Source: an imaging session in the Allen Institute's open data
# A strong stimulus that turns most inhibitory cells down

Large, high-contrast drifting gratings are a standard way to drive visual cortex, and inhibition is expected to rise with the drive. In this mouse most imaged inhibitory neurons did the opposite. Over the first half minute of a series of gratings, about six in ten sank far below their level on a blank screen, and they stayed there until the gratings stopped. For most of them it was the quietest stretch of a 69-minute session. About one cell in twelve went the other way.

The sinking cells were not insensitive to vision. A small patch of the same grating excited them, and so did moving dots. What changed with the stimulus was which inhibitory cells were at work.

## The circuit and the experiment

Inhibitory neurons of the cortex come in several families. Parvalbumin (PV) cells inhibit the cell bodies of excitatory neurons, and somatostatin (SST) cells inhibit their dendrites. Cells containing vasoactive intestinal peptide (VIP) mainly inhibit SST cells, which inhibit them in return. Layer 1, at the surface, holds further types that act on the topmost dendrites. The balance among these families sets where inhibition lands on an excitatory cell.

Here all the families carried the same calcium indicator, jGCaMP8s, so they were seen together but could not be told apart. Any family name given to a recorded cell below is a guess. The recording followed 425 cells in the primary visual cortex of a five-month-old female mouse, in eight planes from 47 to 328 µm deep, about 9.5 times a second. Activity means fluorescence, with the glow of the surrounding mesh of fibres (the neuropil) subtracted. Percentages are changes in fluorescence, not in firing rate.

The mouse belonged to a learning study but had no task that day. Head-fixed on a disc, it ran 63% of the time, typically at 49 cm/s. It saw 12 minutes of small grating patches, a ten-second blank, two minutes each of large gratings, grey screen and black screen, and 51 minutes of moving dots. Large gratings and dots came for one second at a time with half-second gaps. The settings of individual dot trials were not available, so their timing was inferred from the display's rhythm, which the cells followed closely.

## Gratings suppress the majority slowly and release it quickly

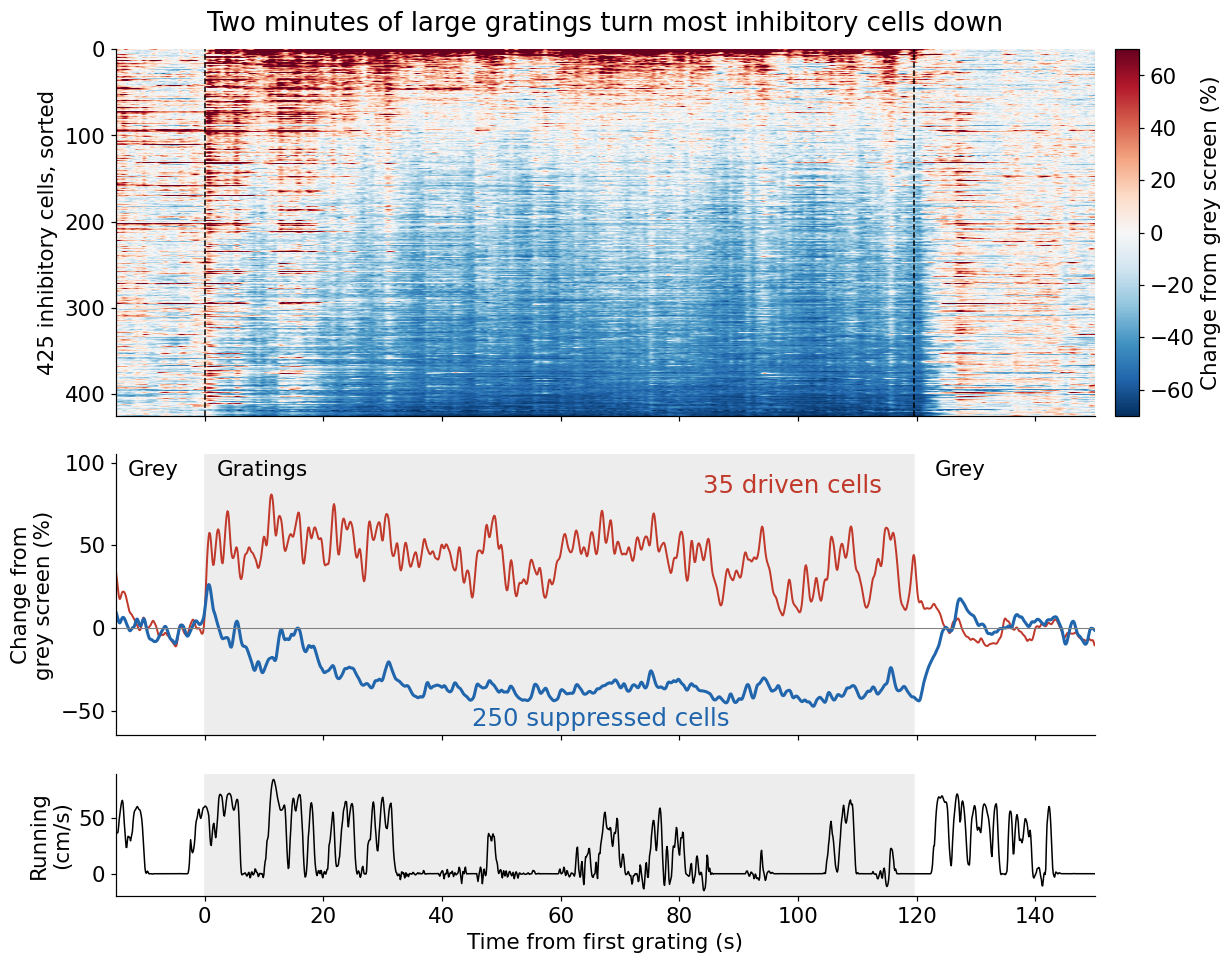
During the last 100 seconds of gratings, the median cell was 24% dimmer than on the grey screen that followed. In 250 cells (59%) the drop exceeded 10% both when the mouse ran and when it stood still. These "suppressed cells" fell by a median of 36%. By the same standard 35 "driven cells" (8%) rose, by a median of 28%. The two groups are the ends of a continuum. Both occurred at every depth, with suppression ranging from about half of layer 1 cells to 72% at 123 µm.

The suppression had to build. The very first grating excited the suppressed cells, lifting them 25% above their grey level. They dipped below grey within a few seconds, rebounded during a fast run, and settled after half a minute, when the mouse also stopped. The decline had a time constant of 17 seconds, or 10 to 13 once running is allowed for. After that, each new grating changed them by less than 1% on average, because they stayed down through the gaps. Judged only against the moment before each grating, the group would seem unresponsive.

Recovery was faster. The cells began to climb about a second after the last grating and were halfway back by 2.8 seconds, just before the mouse set off again. The driven cells, by contrast, rose with the first grating and remained active throughout the series.

The mouse ran less during gratings than during grey (31% against 53% of the time), but its recent running predicts only 6 or 7 points of the group's average 37% fall. Fading of the indicator cannot explain a drop that reverses in seconds. Measured from the images' estimated dark level, the neuropil dimmed by about 20%, and the suppressed cells by 37% with no subtraction. The labelled fibres are inhibitory and should share the fall, although increased blood flow could add some general dimming. A shift of focus is unlikely to dim all eight planes at once. A fall in arousal remains possible, because no pupil measurement was available and the series was shown only once.

Part of this is known. High-contrast gratings excite SST cells and push many VIP cells below baseline (Millman and colleagues, 2020). The surprise is the extent, which is probably more than VIP cells alone can account for. With half-second gratings, Bugeon and colleagues (2022) found that responsive PV and SST cells were almost always excited, although two other families, Lamp5 and Sncg, included inhibited cells. A plausible mechanism is that the driven cells include SST cells, which inhibit other interneurons and also quiet the excitatory cells that feed them. But the driven cells switched on at once and the suppression took many seconds, so a slower process is probably involved too. Adaptation of excitatory input and accumulating slow inhibition are both candidates.

## The cells that large gratings drive have small receptive fields

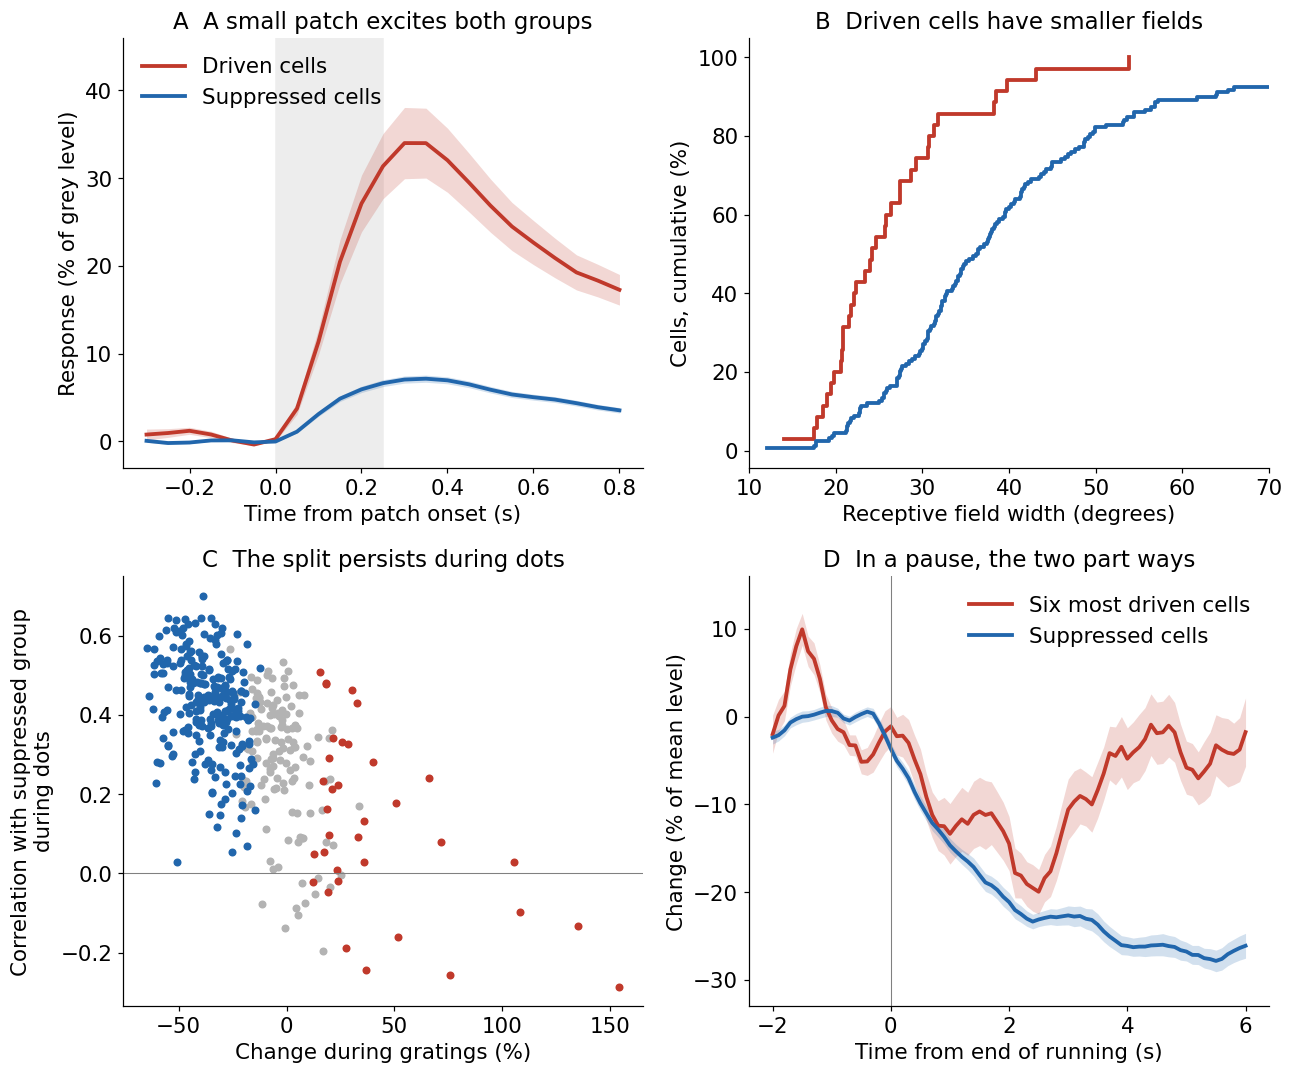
Nearly all cells (95%) were sensitive to where a small patch appeared. Their receptive fields, the regions of the screen that affected them, clustered near its centre and shifted in an orderly way, by about 6 degrees per 100 µm of cortex. Only 8% of cells detectably preferred some directions of the large grating, though each was shown only about ten times.

The patches had the same contrast, stripe width and speed as the large gratings, yet they excited the suppressed cells (panel A). At each cell's best position, measured on separate trials, 94% of them gave a positive response, with a median of 6%. Driven cells gave 24%.

One might expect the cells that thrive on large gratings to gather input from the widest area. Their fields were instead the smaller ones: 24 degrees across at half height, against 36 degrees for suppressed cells with a well-defined field (panel B). Both widths include blur from the patch itself. The difference held without neuropil subtraction (29 against 39 degrees). Narrow fields went with strong responses, however: suppressed and driven cells that answered a patch equally strongly had about the same width.

Millman and colleagues noted a similar paradox in identified cells: VIP cells have larger mapped fields than SST cells, yet prefer smaller gratings. A wide field evidently need not mean a preference for large stimuli. Broad excitation may reach the suppressed cells but be outweighed once a large pattern recruits the inhibition aimed at them. Duration could matter as much as size, since each patch lasted only a quarter of a second and the first large grating excited these cells too.

## Running lifts almost everyone during dots, but the split survives

During the dots, 92% of cells were reliably more active when the mouse ran and 3% were less active. The median difference was 18% of a cell's mean level, and most of it came with the step from standing to slow walking. Running predicted 72% of the variation in average population activity on held-out stretches. The timing and kind of dot trial predicted 2%. The lift was smaller in other scenes: 12% on the black screen, 7% during gratings and only 1% on grey.

Running also roughly doubled visual responses. The commonest kind of dot trial raised the suppressed cells by 7.0% during steady running and by about 3% once the mouse had stood for three seconds. Driven cells likewise kept about half their response at rest (2.6% against 5.6%). That running raises activity in several inhibitory families, in a way that depends on the visual scene, is well established (Pakan and colleagues, 2016; Dipoppa and colleagues, 2018).

Beneath this shared rise, the division seen in two minutes of gratings held for the following dots. With running and the dot rhythm accounted for, a typical suppressed cell fluctuated together with the rest of its group (correlation 0.44), while a typical driven cell barely followed that group (0.10). Across all cells, the more gratings drove a cell, the less it followed the majority (panel C; rank correlation −0.56, or about −0.3 without neuropil subtraction).

The six most strongly driven cells, all between 206 and 328 µm deep, parted from the majority in 42 long pauses in running (panel D). They first dropped along with the others, by 14%. After five seconds their average was back within 4% of its running level, while the suppressed cells had sunk by 27%. Only three of the six recovered fully, the rebound was smaller without neuropil subtraction, and the driven group as a whole merely levelled off.

Dips in the majority tended to be followed by rises in these six cells over the next four seconds (correlation −0.18), rather than the reverse. This weak asymmetry appeared mainly while the mouse stood still, so it may be the same rebound. The majority might hold these cells down until it fades, as in mutual inhibition of the VIP–SST kind, but shared input could give the same order of events.

## The cells reveal two kinds of dot trial, and the mouse tells them apart

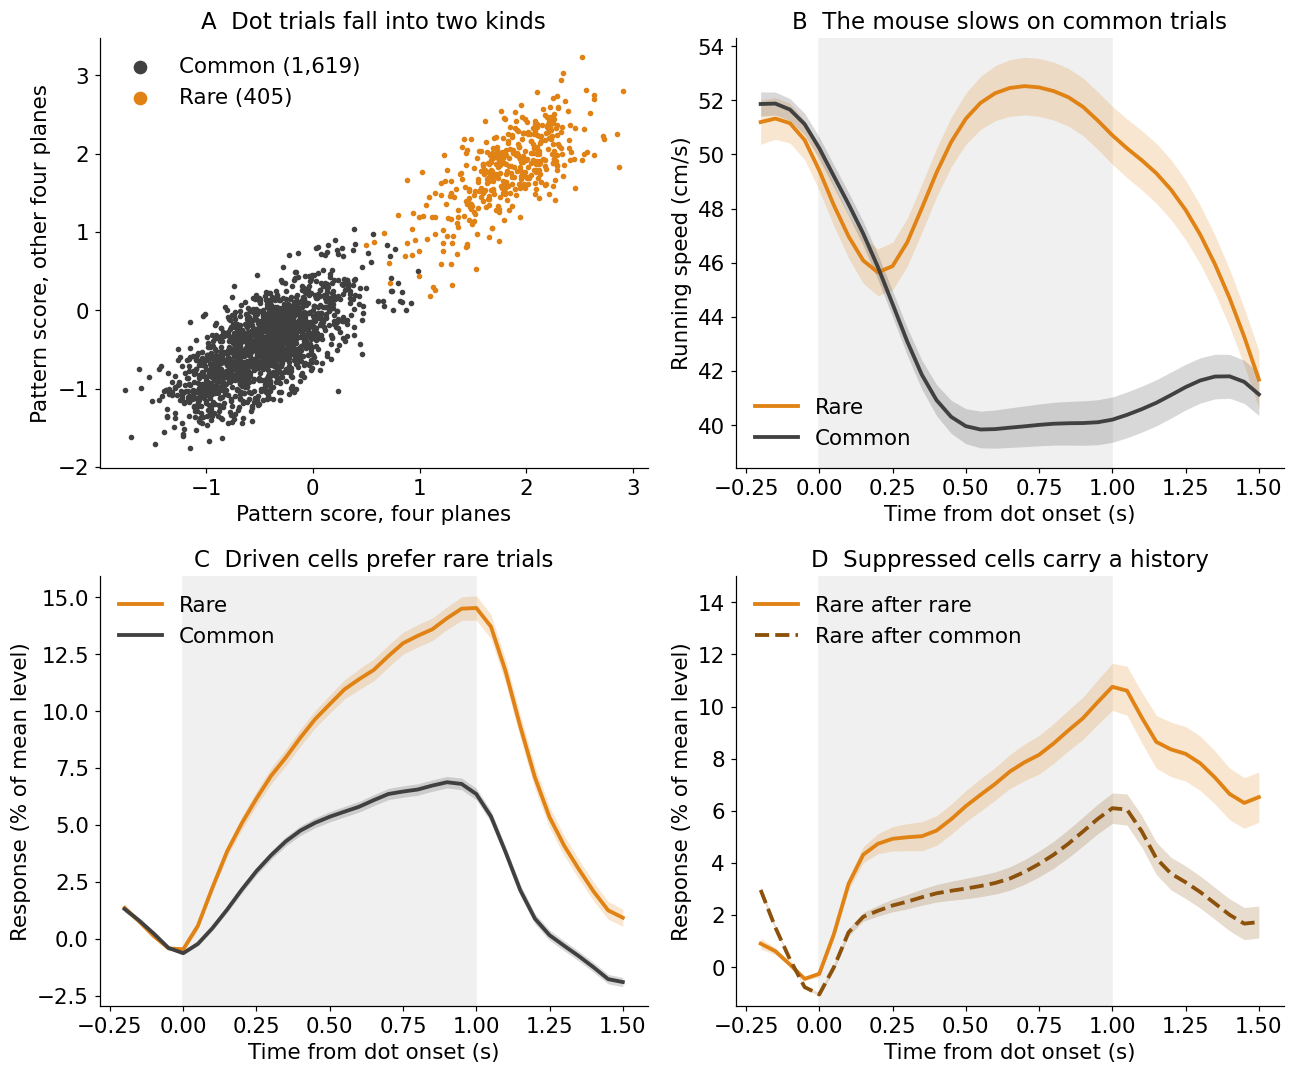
The dot display had a central disc and a wide surround, each of which could be shown or hidden. Although the trial settings are missing, the inhibitory population sorted the 2,024 trials into two clearly separate kinds (panel A). The rare kind made up 405 trials, or 20%. Two separate sets of four planes agreed on 98% of trials, where chance would give 67%.

These behave like stimuli and unlike moods of the animal. A rare trial was followed by another 20% of the time, just as a shuffled sequence would give. The kind of trial could not be read from the cells before onset, but was clear about 0.15 seconds after it. The two kinds stayed distinct when the mouse stood completely still.

Rare trials redistributed activity. During steady running, 138 cells responded more to them and 197 responded less. The driven group doubled its average response, from 5.6% to 11.7% (panel C), although a third of its cells leaned the other way. The suppressed group fell from 7.0% to 5.0%.

The mouse reacted as well (panel B). Starting from about 51 cm/s, it ran 13 cm/s slower on common trials than on rare ones, and the speeds parted about a quarter of a second after onset. It came to a near stop on 15% of common trials and 4% of rare ones. Including trials begun at rest, it gained about 7 cm/s on rare trials and lost about 4 on common ones. The gap in speed persisted through every quarter of the block, so passive viewing was steering the animal's running throughout.

My best guess is that rare trials showed the central disc alone and that common trials included the surround. Rare trials drove the neuropil less, and they were preferred by 56% of cells with central receptive fields but only 35% of more peripheral cells. Wide-field motion is also a plausible reason for a running mouse to brake. This is thin evidence, and it would mean that cells driven by large gratings favour the smaller dot display. Another stimulus setting could be responsible.

Whatever the rare trials were, dots did not act like gratings. Common dot trials excited 201 of the 250 suppressed cells, whose median level over the dot block was only 5% below grey. If those trials did fill the screen, size alone cannot explain the suppression. Continuous, aligned stripes may be needed, although the two displays probably also differed in brightness and contrast.

## The majority's response to a rare trial depends on what came before

During steady running, a rare trial raised the suppressed cells by 7.8% if it followed another rare trial, and by 4.0% if it followed a common one (panel D). Common trials seemed to favour repeats too, at 7.6% after a common trial and 4.0% after a rare one. But that difference lay in the starting point, which was 3 points higher after a rare trial. Common trials brought the cells to 10% above their mean after either kind, whereas rare trials brought them to 13% after a rare trial and only 6% after a common one.

Lingering calcium cannot easily explain this, since it would add equally to both kinds of following trial. None of 2,000 shifted trial sequences gave so large an effect, and it remained with running speed allowed for. It faded over two or three trials, about 3 to 4.5 seconds. The driven cells also started higher after a rare trial, but their rise on a second one was no larger: 11.2%, against 11.9% after a common trial.

The majority therefore carries a trace of the last few seconds. Rare trials may sensitise the cells, as Heintz and colleagues (2022) found for VIP and PV cells during ten seconds of a small grating. Or common trials may leave behind adaptation or inhibition, from which a rare trial gives time to recover. The second would resemble the way large gratings wear these cells down, but this session cannot separate the two.

## Darkness shifts inhibitory activity towards the surface

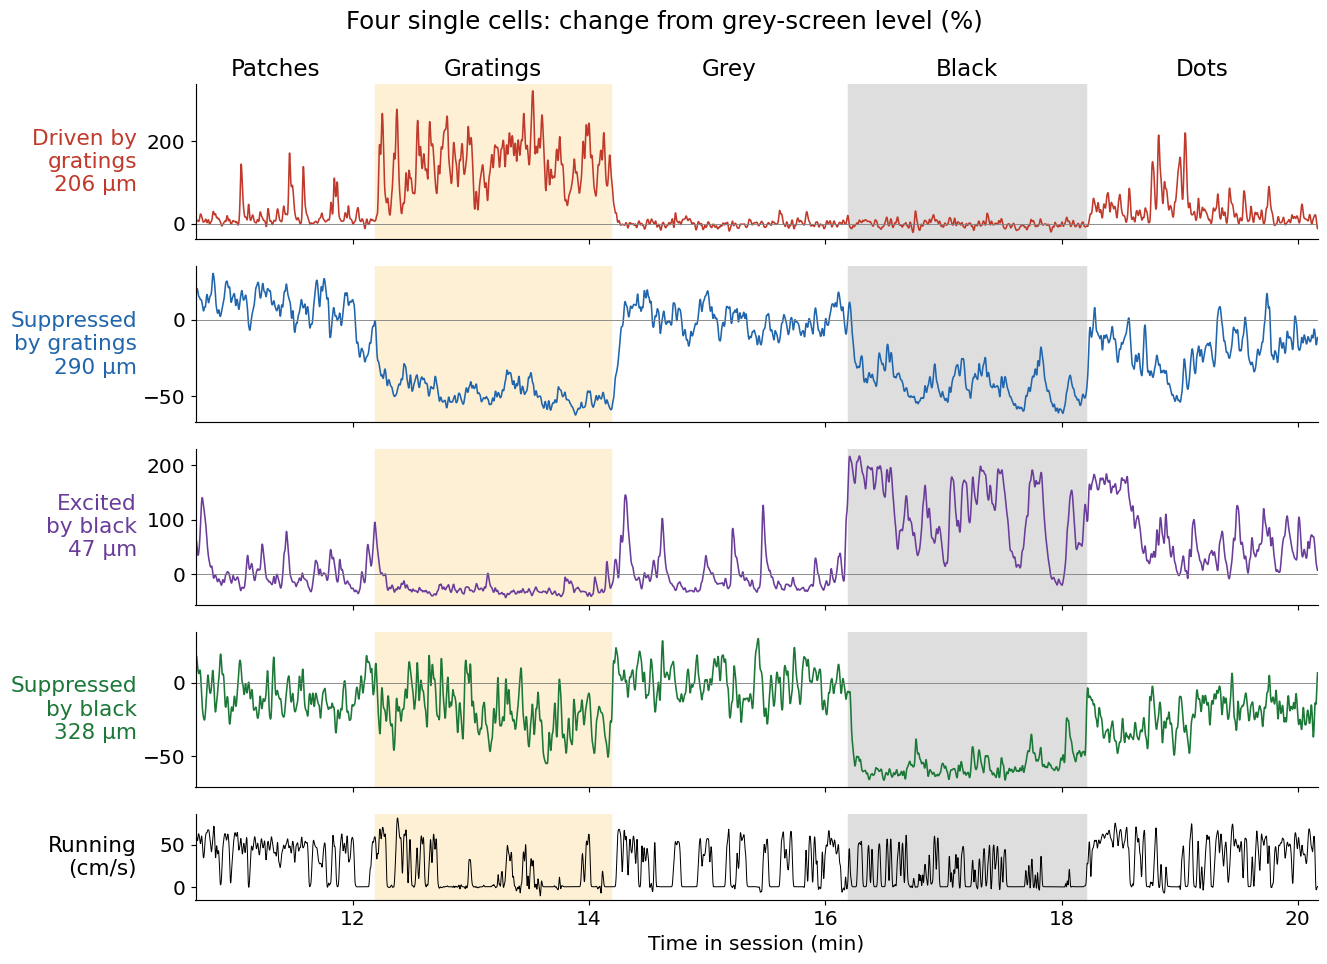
A blank screen was not a single resting state. When grey turned to black, 31% of cells in the upper three planes rose by more than 10%, and 13% fell by as much, whether the mouse ran or stood. In the deepest three planes the balance reversed: 11% rose and 22% fell. Without neuropil subtraction far fewer cells pass these thresholds, but the trend with depth remains.

Some of the session's most unusual cells appeared here. Three layer 1 cells more than doubled their fluorescence over the two minutes of darkness, rising by 111 to 129%. One cell at 328 µm dropped by 56% and stayed down until the dots began. The most strongly grating-driven cell, which had risen by 154% during gratings, was nearly flat on both blank screens and ignored the change between them.

If calcium reflects output, darkness may strengthen inhibition near the top of the cortex, where feedback from other areas arrives. The cause could be luminance, or the alertness brought on by a sudden change. Two of the three layer 1 cells had also been highly active during the patches, so they are not pure darkness detectors. There was only one such transition.

The end of darkness produced the session's largest population response. Four seconds after the dots began, mean activity stood 62% above grey, whereas peaks after the first minute of dots reached only about 40%. Nearly half of this surge faded within 20 seconds while the mouse kept running fast, so speed alone does not explain it. Novelty and the return of light are both possible causes.

## Most cells are continuously active, and a few burst

Excitatory cells in these layers are known for long silences broken by brief events. The inhibitory cells here were far from sparse. The median cell spent 82% of the session above the lowest quarter of its own range. Its fluctuations were nearly symmetric, and in 30% of cells they leaned towards dips. Noise is symmetric too, so the better sign of ongoing activity is how far the cells could fall. At a given moment 89% were above that quarter mark while the mouse ran during dots, 66% on the grey screen and only 25% during gratings.

Only 39 cells (9%) were dominated by distinct bursts during the dots. They were concentrated near the surface, making up 23% of cells in the top two planes and 5% below. A typical one produced a large event about once a minute, roughly doubling its fluorescence for two seconds. Running filled about two-thirds of the time but held 86% of the events. Events this long are probably trains of spikes, perhaps set off when visual and arousal-related inputs coincide.

Continuous activity in the rest probably reflects steady firing smoothed by a slow indicator, and such cells are also the easiest to find in an image. It is what makes the grating result possible: cells that are already active on a blank screen can signal by withdrawing. Whether their withdrawal frees the excitatory cells, or merely follows a fall in excitatory activity, cannot be seen in a recording of inhibitory cells alone.

